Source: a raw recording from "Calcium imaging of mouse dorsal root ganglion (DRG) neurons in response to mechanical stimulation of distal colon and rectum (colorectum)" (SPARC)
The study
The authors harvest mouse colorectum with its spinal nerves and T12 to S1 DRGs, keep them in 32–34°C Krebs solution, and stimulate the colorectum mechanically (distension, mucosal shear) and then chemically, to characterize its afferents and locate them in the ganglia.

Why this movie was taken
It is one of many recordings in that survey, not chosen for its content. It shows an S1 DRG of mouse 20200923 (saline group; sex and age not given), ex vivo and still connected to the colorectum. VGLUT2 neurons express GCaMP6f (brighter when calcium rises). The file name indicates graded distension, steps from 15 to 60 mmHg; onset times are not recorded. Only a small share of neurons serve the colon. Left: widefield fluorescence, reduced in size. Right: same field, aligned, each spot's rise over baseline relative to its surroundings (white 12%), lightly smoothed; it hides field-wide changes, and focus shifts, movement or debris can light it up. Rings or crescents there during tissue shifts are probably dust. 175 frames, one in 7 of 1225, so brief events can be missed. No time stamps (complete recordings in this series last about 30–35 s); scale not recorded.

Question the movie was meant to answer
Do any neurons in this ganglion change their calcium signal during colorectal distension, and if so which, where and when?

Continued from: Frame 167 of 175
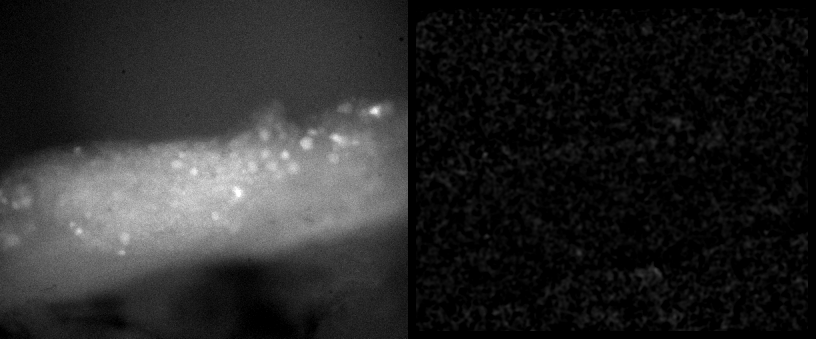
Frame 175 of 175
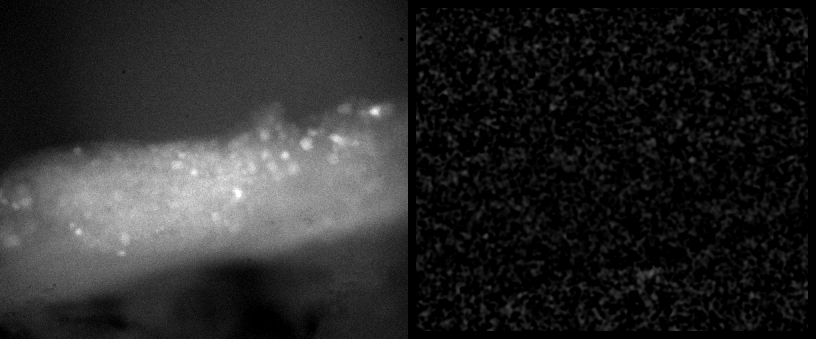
The ganglion ends the recording quiet, with no neuron raising its calcium during the last 1.5 s or so (at the usual recording length). The small neuron near the far edge loses its last trace to noise by about frame 170, so its clearance is essentially complete. The interior neuron and the one toward the bright-tipped end stay silent well after the last tissue shift, which was small and away from the crowded margin, so it says little about movement in the exciting direction. Faint points among the crowded-margin somata come and go without growing, and the far-edge patch persists without a soma, both fitting position effects.

Overall, the interior neuron is the best candidate colorectal afferent: it brightened with all four slides toward the crowded margin, progressively less. The neuron toward the bright-tipped end responded about 1 s later in each, most strongly in the fourth. The far-edge neuron fired once, around the end of the fourth. The slides grew from first to fourth and each was held for about 4–5 s, as expected of the 5 s steps of 15, 30, 45 and 60 mmHg used in earlier work with this preparation (PMC6513768). Without a pressure trace, distension remains the very probable, not demonstrated, cause, and nerve traction cannot be excluded.

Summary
Sensory neurons in this sacral ganglion convert spikes arriving from the periphery into somatic calcium rises, which GCaMP6f reports. Most somata stayed silent, and three showed activity. Times assume a 30–35 s recording.

After a quiet start, the ganglion slid toward its crowded margin four times (from frames 7, 40, 73 and 105), each time farther (about 1 : 1.4 : 1.7 : 2.5), holding roughly 4–5 s and then returning most of the way. A neuron in the ganglion's interior raised its calcium within a step or two of every slide: from frame 9 (about 2 s), 41 (8 s), 74 (14 s) and 106 (20 s). The rises shrank from first to fourth. The first only halved before the second began, and a slowly clearing remnant lasted until about frame 145.

A neuron toward the bright-tipped end joined about 1 s after each slide, at similar modest strength three times and then most strongly from frame 109 to 129 (about 20–24 s), fading by 143. A small far-edge neuron rose from frame 128, peaked near 139–143 (about 26 s), after the tissue returned, and recovered by 170. The ganglion ended quiet.

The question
The movie answers it in large part. Two neurons changed calcium repeatedly in a pattern expected of distension-sensitive afferents. The interior neuron rose with all four slides (frames 9–39, 41–72, 74–96, 106–113), while its immediate neighbour stayed steady. The neuron toward the bright-tipped end joined later each time (from about frames 14, 45, 78 and 109). The four growing holds match the steps of 15, 30, 45 and 60 mmHg, 5 s each, used earlier with this preparation (PMC6513768). If they are those steps, both cells answer the lowest pressure, as low-threshold afferents do.

A second recording from the same ganglion shows the same four displacements. Cells at the three matching positions respond again: the interior one to all four, the bright-tipped-end one weakly to the first two and strongly to the last two, and the far-edge one once, again peaking about 2 s after the fourth return. This makes spontaneous firing unlikely for the first two and less likely for the third.

Which cells and when is fairly clear, although sampling one frame in seven could miss brief events. That distension was the cause is still inferred: no pressure trace is available, tissue movement stands in for the stimulus, and nerve traction remains possible.

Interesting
1. The interior neuron responded less with each step although displacement grew, while the neuron toward the bright-tipped end responded most to the last. Desensitization of the first and graded coding by the second could explain this. In the second recording the interior neuron reached similar peaks in all four steps, so its decline is not a fixed property; focus, which differs between recordings, may contribute. Confidence is high for the pattern, low for the cause. Randomized pressure steps with rest periods, imaged at a fixed depth, would separate them.

2. The interior neuron's second and third responses waned while the tissue stayed displaced. Adaptation of its endings or relaxation of the gut wall could do this. Confidence is moderate. Recording pressure and gut diameter, and comparing fixed-pressure with fixed-volume stretch, would help.

3. The far-edge neuron began around the end of the fourth step and peaked about 2 s after the return, in both recordings. It may sense unloading or a rebound contraction after the strongest stretch, or fire a delayed after-discharge to it. Confidence is high that calcium rose, moderate that the fourth step triggers it, low on how. Repeated releases from each pressure, with and without blocking smooth-muscle contraction, plus colonic retrograde tracing would test it.

